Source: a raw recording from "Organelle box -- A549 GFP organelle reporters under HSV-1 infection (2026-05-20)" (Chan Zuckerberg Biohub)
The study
Live A549 human lung adenocarcinoma cells, each well carrying one GFP-tagged organelle marker, are filmed uninfected or infected with mCherry-tagged herpes simplex virus 1 (HSV-1) at MOI 3, on a spinning-disk confocal.

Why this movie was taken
It is one of 9 uninfected control fields from well A2, for comparison with 16 infected fields from well B2 carrying the same marker. It was not chosen for what it shows and may be uneventful. Top left: GFP-GOLGA2 (Golgi apparatus marker), maximum projection that may not span the cells' whole depth. Top right: label-free phase, one plane, reconstructed from brightfield. Bottom left: the viral mCherry channel, one plane; no virus was added to this well. Bottom right: Hoechst (DNA), one plane. Only 8 frames, every 3 h from 0 to 21 h after virus was added to the infected wells; 0.349 µm per pixel. Cells can move, divide or detach unseen between frames. Fluorescence is reduced in size and shown at fixed contrast with gamma 0.7; the brightest parts can saturate. No correction for bleaching, drift or focus was added. Fields of one well may overlap and are not independent replicates.

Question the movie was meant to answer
Without virus, what do the Golgi marker, cell outlines and nuclei look like over 21 h, and do they change?

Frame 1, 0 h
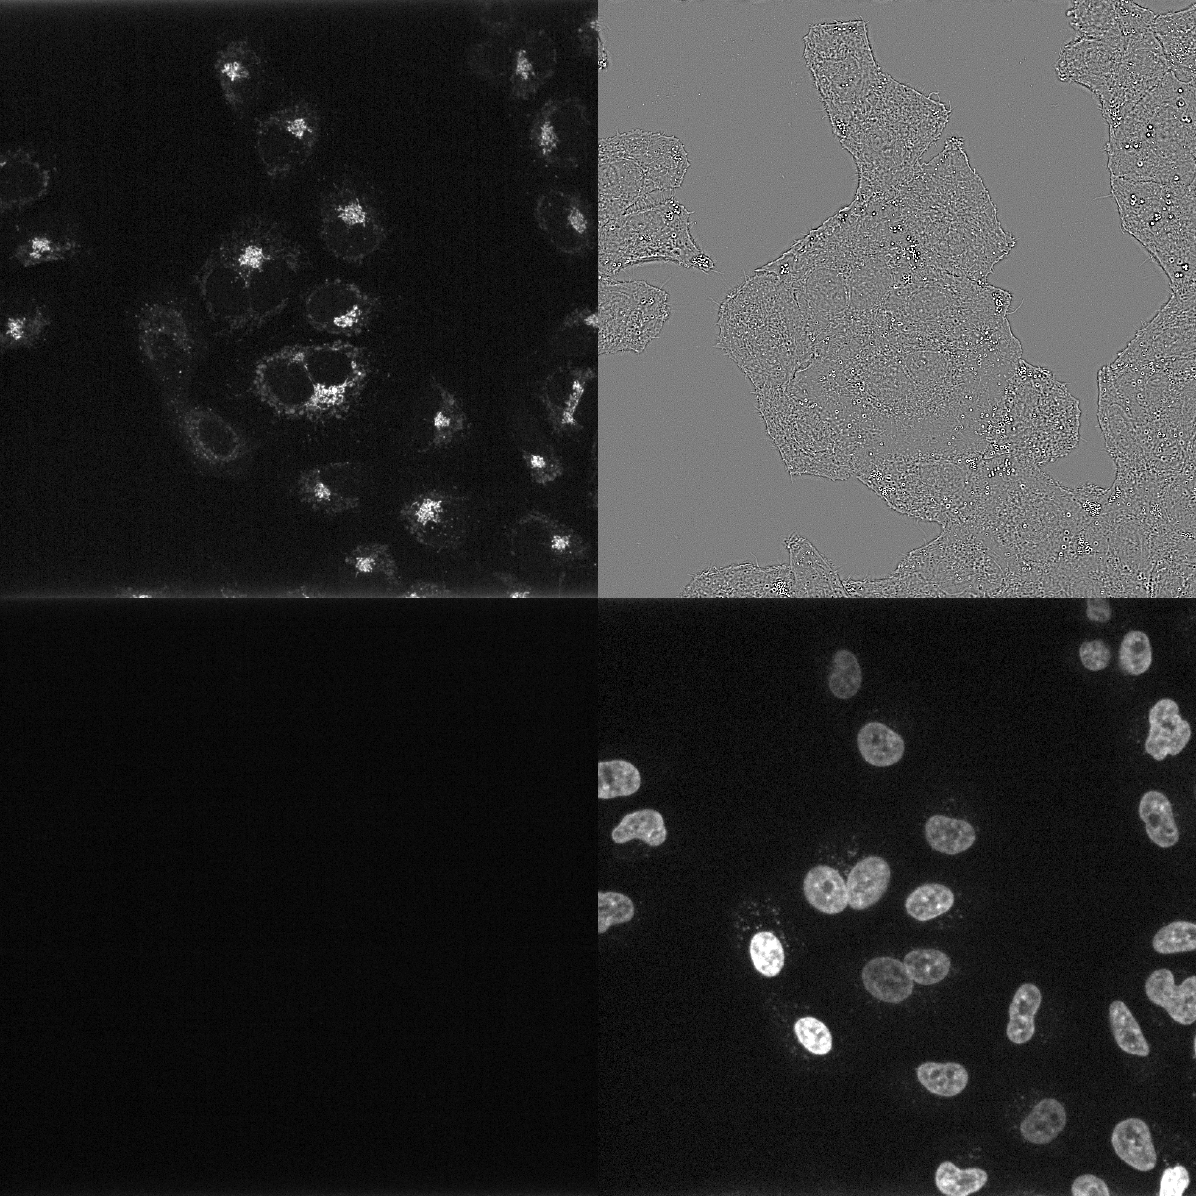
These A549 lung epithelial cells carry GFP-tagged GOLGA2 (GM130), a matrix protein of the cis-Golgi. GM130 helps to tether incoming vesicles and link stacks into a ribbon, which microtubules and dynein normally gather near the centrosome. In other work, HSV-1 infection fragments and disperses the Golgi, so this virus-free well shows how much Golgi, nuclei and cell shape vary on their own.

At the start the cells are spread and adherent, forming flat islands with open substrate still available for migration and growth. Most hold one compact GOLGA2 cluster against one side of the nucleus, as expected of an interphase ribbon, plus a weaker perinuclear haze, perhaps tagged protein outside the ribbon. Two pairs of touching nuclei each appear to share a cytoplasm: one pair has a single Golgi at their junction, the other a broader Golgi with signal wrapping both nuclei. These are probably binucleate cells.

Two neighbouring cells have small, intensely Hoechst-stained nuclei and only diffuse GOLGA2 without a clear ribbon; low expression, dispersal or early stress could explain this. Several other nuclei are lobed, and none shows clear mitotic chromosomes. Faint cytoplasmic Hoechst specks may be dye in lysosomes or mitochondrial DNA. The mCherry channel is dark, consistent with no infection.

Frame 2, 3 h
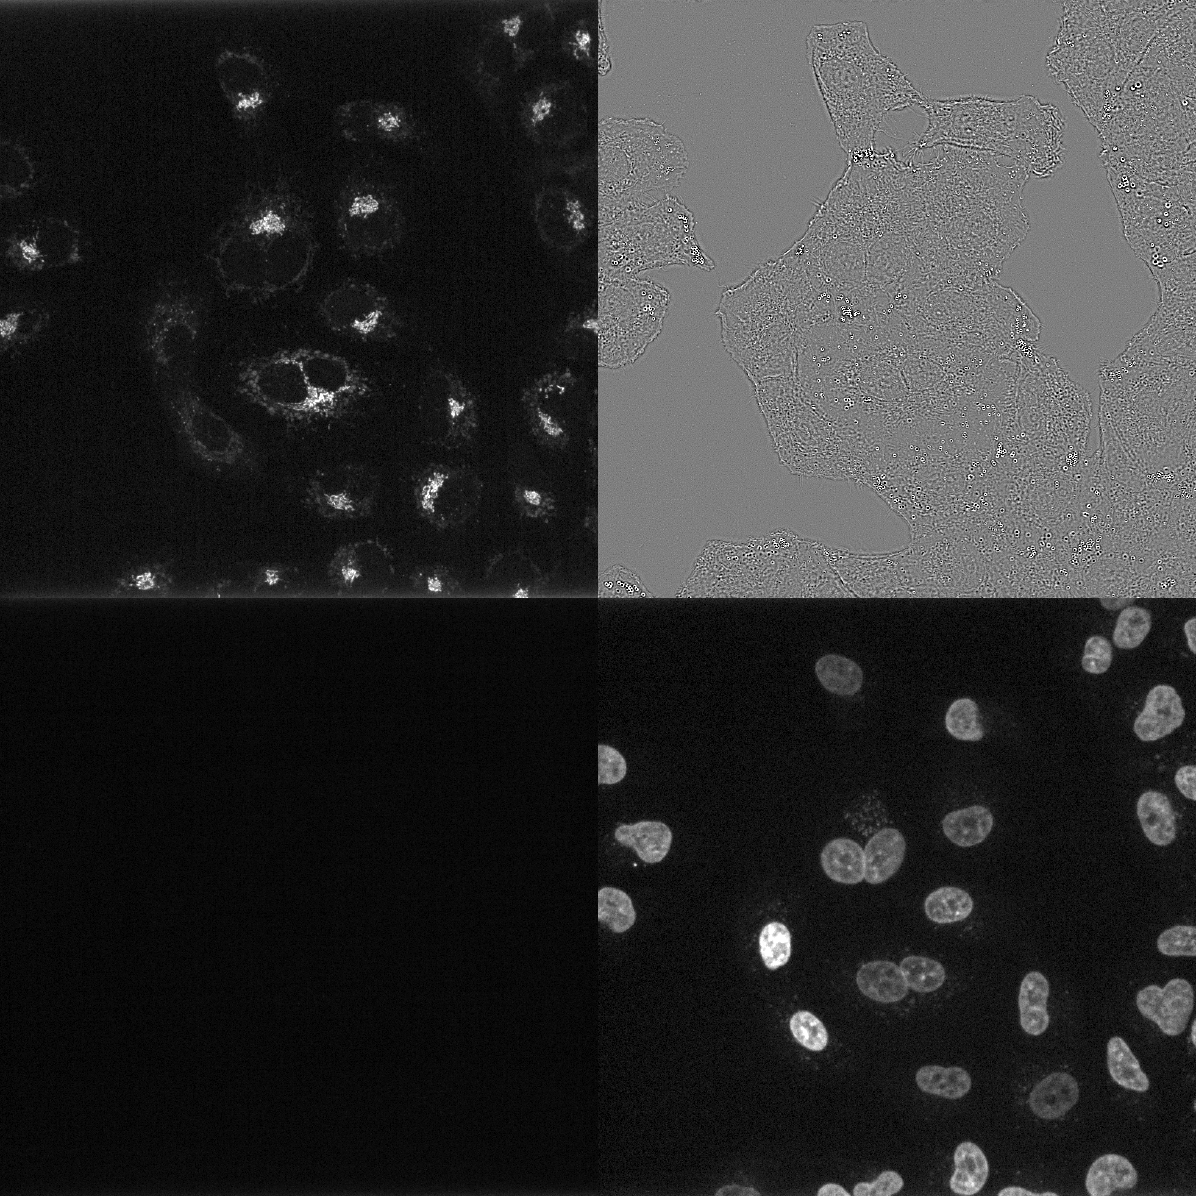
Over these 3 h the cells mainly migrate and rearrange, while most keep a compact GOLGA2 cluster. At the top of the central island one cell has moved sideways by more than a nuclear diameter, opening a gap beside its upper neighbour while staying attached at both ends. Its Golgi lies ahead of the nucleus, which is notched on that side. This fits the centrosome and Golgi orienting toward the front, as in other migrating cells, where secretion can supply the leading edge. Islands at the lower edge have also spread into open substrate.

In one cell with a lobed nucleus, the Golgi is now two main clusters, so some ribbon separation occurs without virus.

Both touching nuclear pairs stayed together, strengthening the binucleate reading. In one, Hoechst specks gather beside the Golgi, favouring lysosomes over mitochondrial DNA. The two Hoechst-bright cells remain attached with intact nuclei and diffuse GOLGA2, arguing against rapid apoptosis. mCherry stays dark.

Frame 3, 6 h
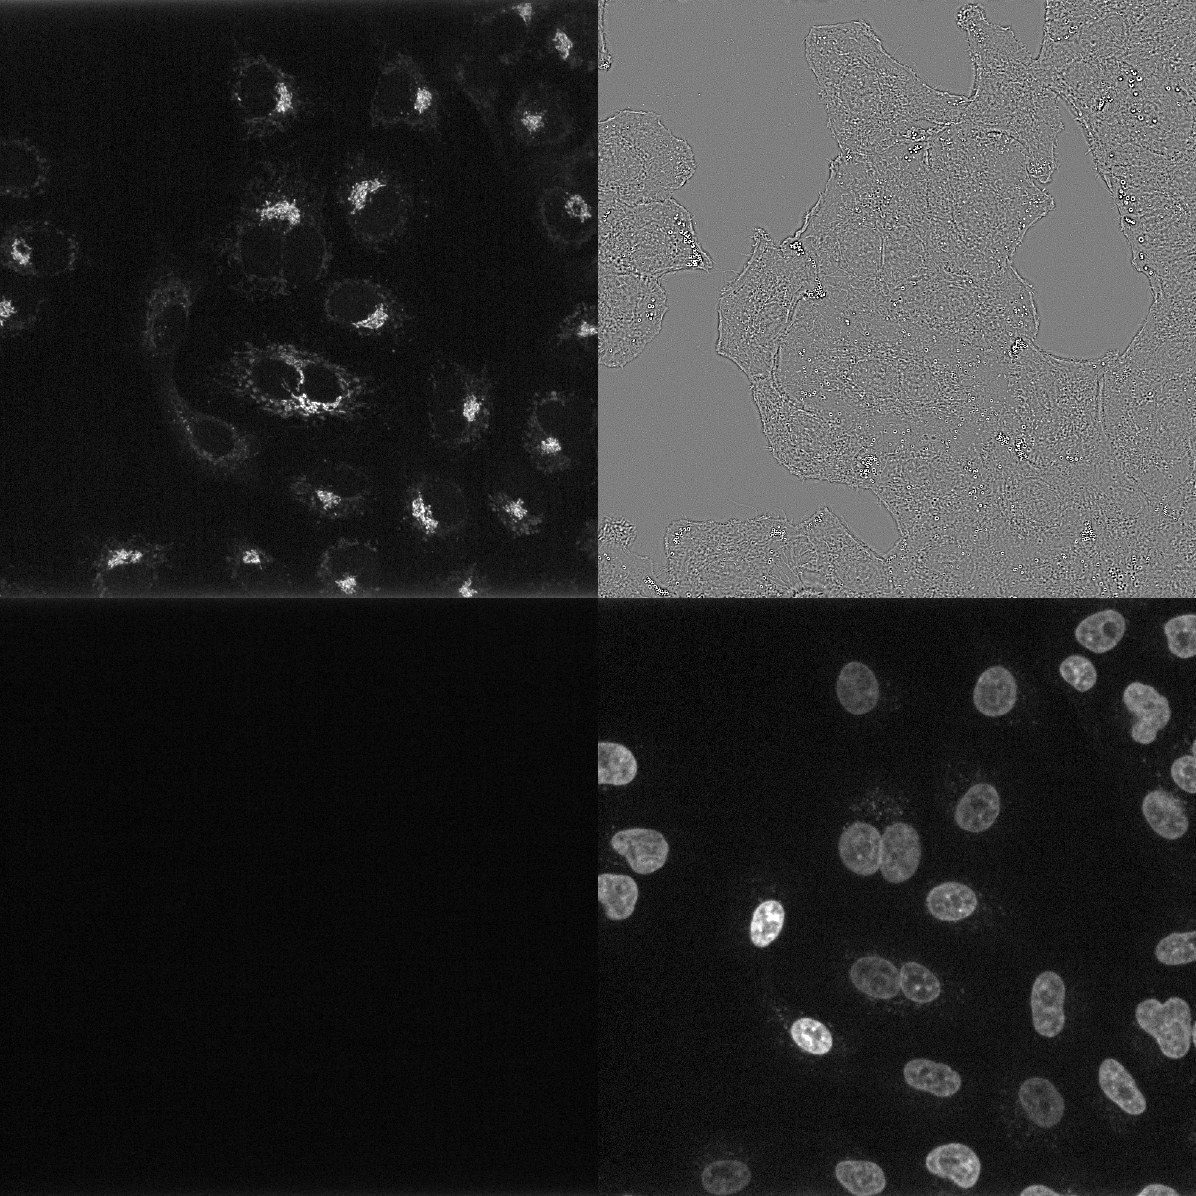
The cells are still migrating, and the channel between the central island and the island beside it is being sealed. The two were already continuous along their lower side at the start; now the travelling cell at the top of the central island has moved on, sent a process into open substrate and met the neighbouring island, while the cells lining the narrow lower part of the channel have zipped together. What remains is an enclosed gap of roughly 1,900 µm². The space the travelling cell had opened beside its upper neighbour has closed. Its Golgi still lies on the side facing the new contact, while its notched nucleus has become oval, so the notch was probably temporary deformation. In the upper neighbour, the Golgi has swung around the nucleus, showing that ribbon position is dynamic without virus.

The Golgi that had formed two clusters now has one dominant cluster and fainter remnants, so that separation was at least partly reversible. By contrast, GOLGA2 in the lower binucleate cell is more spread around both nuclei.

The upper Hoechst-bright cell has partly drawn away from the island, but both such nuclei remain intact. At the lower border a cell has pulled in its margin and left a fan of retraction fibres, as cells do on entering mitosis; its chromosomes lie outside the field, so this is only probable. No condensed chromosomes are visible, and mCherry stays dark.

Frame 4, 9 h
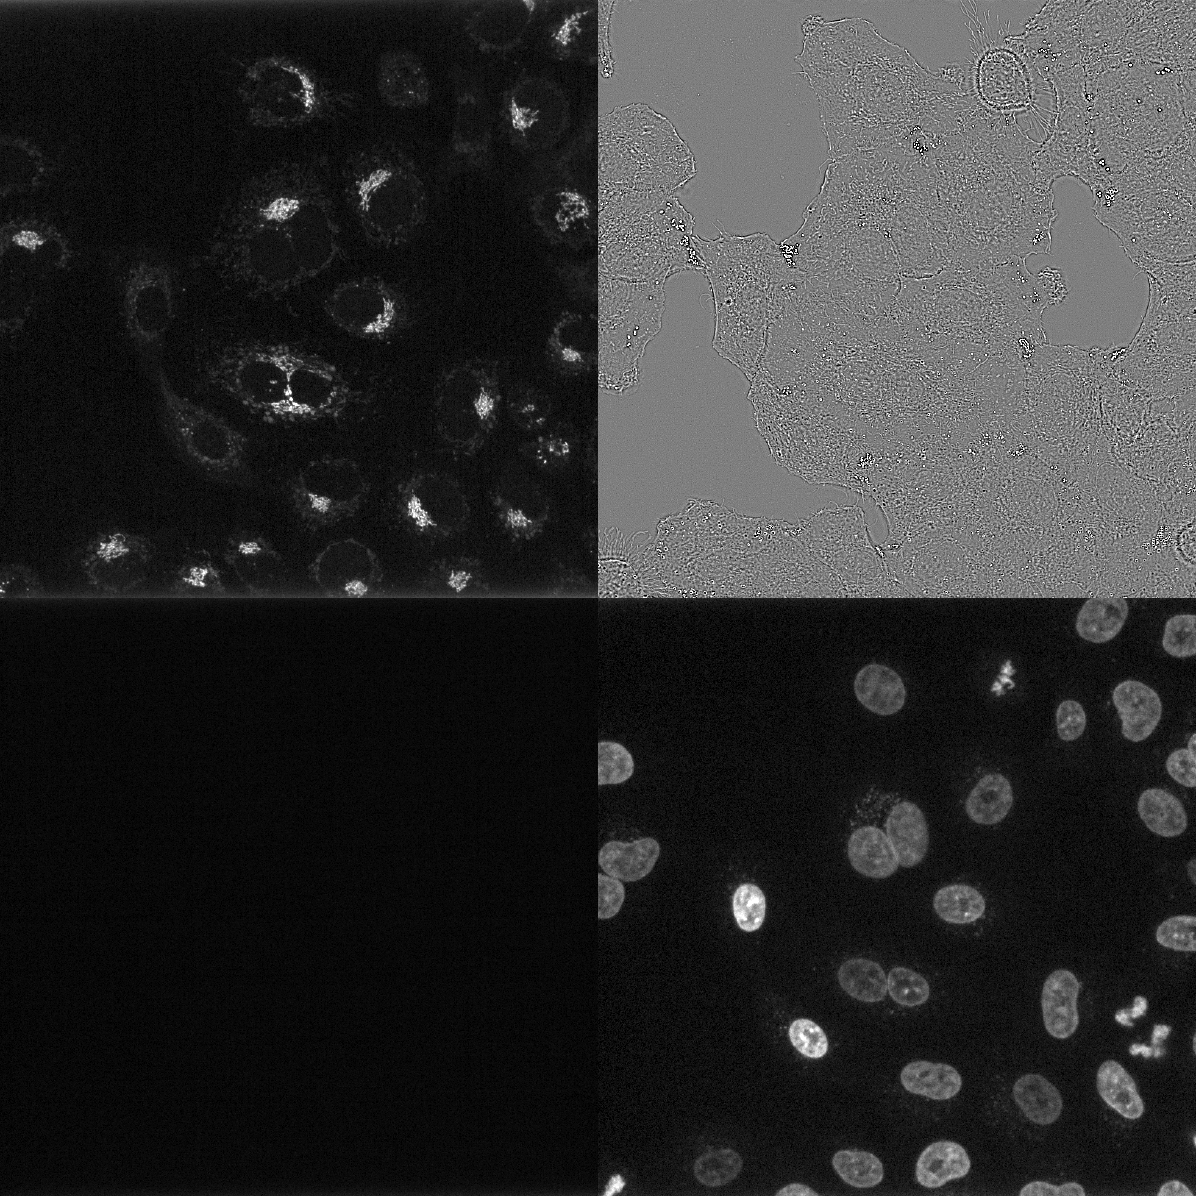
Several cells have now entered mitosis, so Golgi dispersal here includes a normal cell-cycle event. The travelling cell at the top of the central island has rounded up, leaving retraction fibres anchored to the substrate. Its chromosomes are condensed, probably in prometaphase or metaphase, and its compact GOLGA2 cluster has become diffuse. In other work, mitotic CDK1 phosphorylates GM130, which helps block its binding to the tether p115 as the ribbon breaks down (PMC6754406). Another rounded cell at the lower left border also has condensed chromosomes and retraction fibres, but keeps a few bright GOLGA2 puncta, so mitotic remnants differ between cells.

Across the sealed channel, the cell with the strongly lobed nucleus, whose Golgi had earlier split in two and partly recollected, now holds two separate, dense, roughly parallel chromatin masses. GOLGA2 lies in scattered patches nearby, favouring late anaphase or telophase with the Golgi reassembling, though the irregular masses leave abnormal segregation or nuclear fragmentation possible.

The enclosed gap has lost about 40% of its area in 3 h. The upper Hoechst-bright cell has reached the neighbouring island, so its earlier retreat was not detachment. Both binucleate cells remain in interphase, and mCherry stays dark.

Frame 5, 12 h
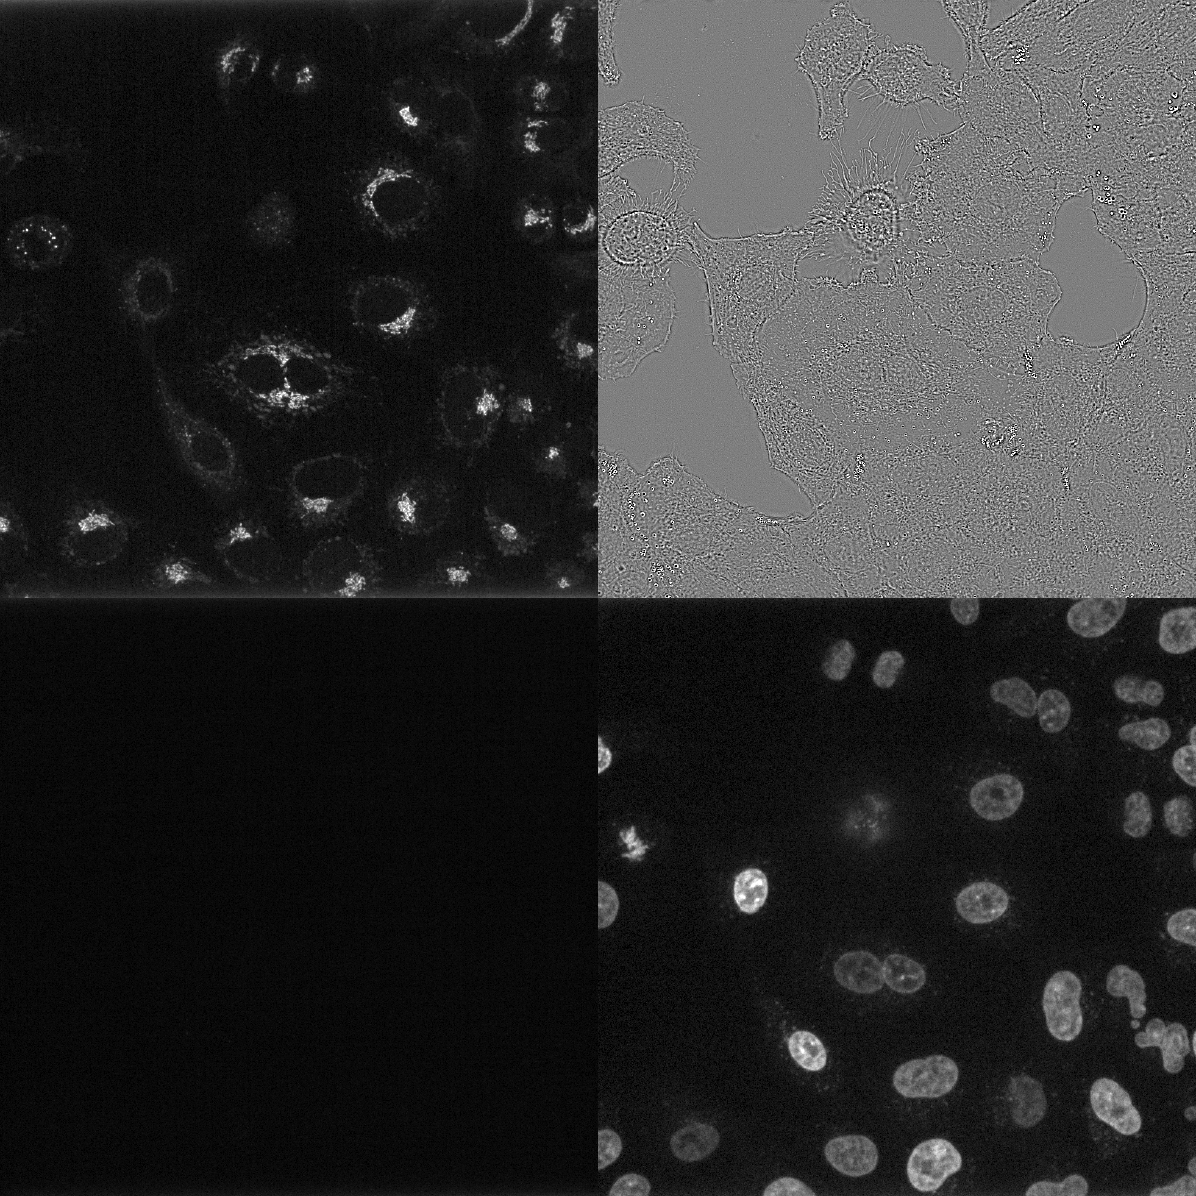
A wave of division is passing through these islands, and the Golgi is being dismantled and rebuilt with it. The upper neighbour has probably divided, since two small separate cells, each with its own GOLGA2 cluster, now lie where it was. Two cells toward the opposite edge also appear replaced by pairs. The migrating cell is no longer in mitosis, but its daughters cannot be assigned with certainty.

The upper binucleate cell has rounded on retraction fibres and lost its Golgi and both nuclear outlines, so it has probably entered mitosis. Its blurred Hoechst suggests chromosomes outside the imaged plane. At the left edge, another rounded cell has condensed chromosomes encircled by GOLGA2 puncta, so mitotic Golgi remnants vary in appearance.

The irregular chromatin masses have become misshapen nuclei with small satellite bodies, each beside a compact Golgi. That favours mitotic exit after missegregation over apoptosis. The lower binucleate and Hoechst-bright cells remain in interphase; mCherry stays dark.

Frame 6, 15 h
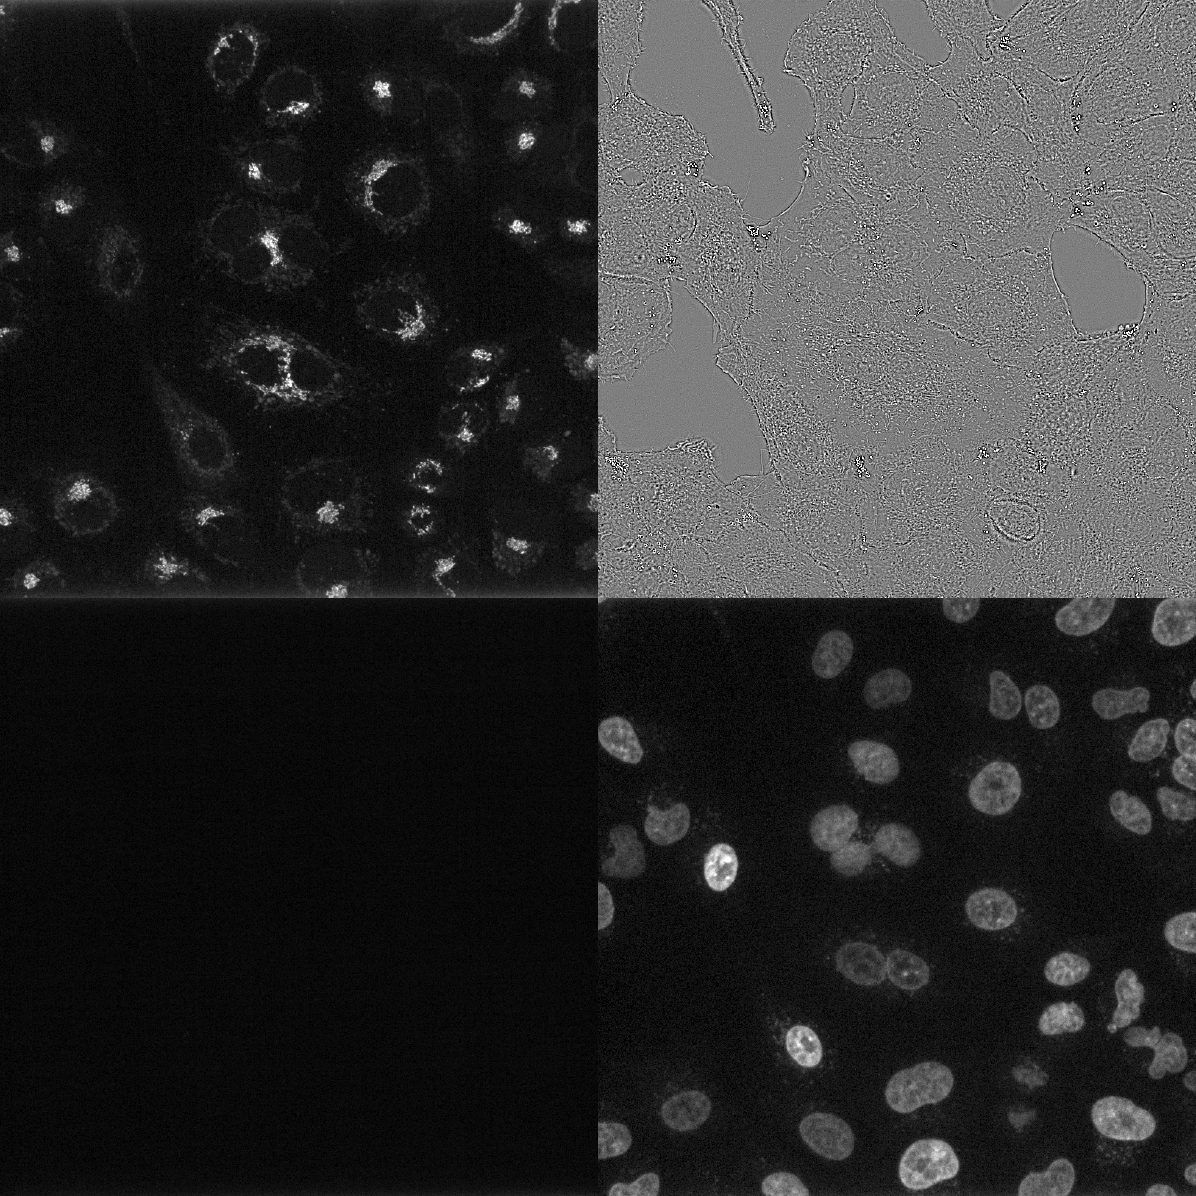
Several cells have left mitosis and rebuilt their Golgi, and the probable mitotic binucleate cell seems to have divided abnormally. Where it had rounded up there are now three clustered nuclei around one shared GOLGA2 cluster, plus a nearby single nucleus with its own Golgi. Four nuclei would fit a tetraploid cell with extra centrosomes dividing multipolarly with incomplete cytokinesis, though the intervening steps were unseen and a neighbour could have moved in.

The cell with condensed chromosomes near the left edge has probably produced two notched nuclei, each with a compact Golgi, so its puncta came back together within 3 h. On the opposite side, one nucleus has become a pair. Below it, another cell is in late anaphase or telophase: its two small chromatin masses are each ringed by GOLGA2 fragments, consistent with partitioning before the ribbon reforms.

The small upper daughters have spread, and cells have filled the space beneath them. The misshapen nuclei, lower binucleate and Hoechst-bright cells persist; mCherry stays dark.

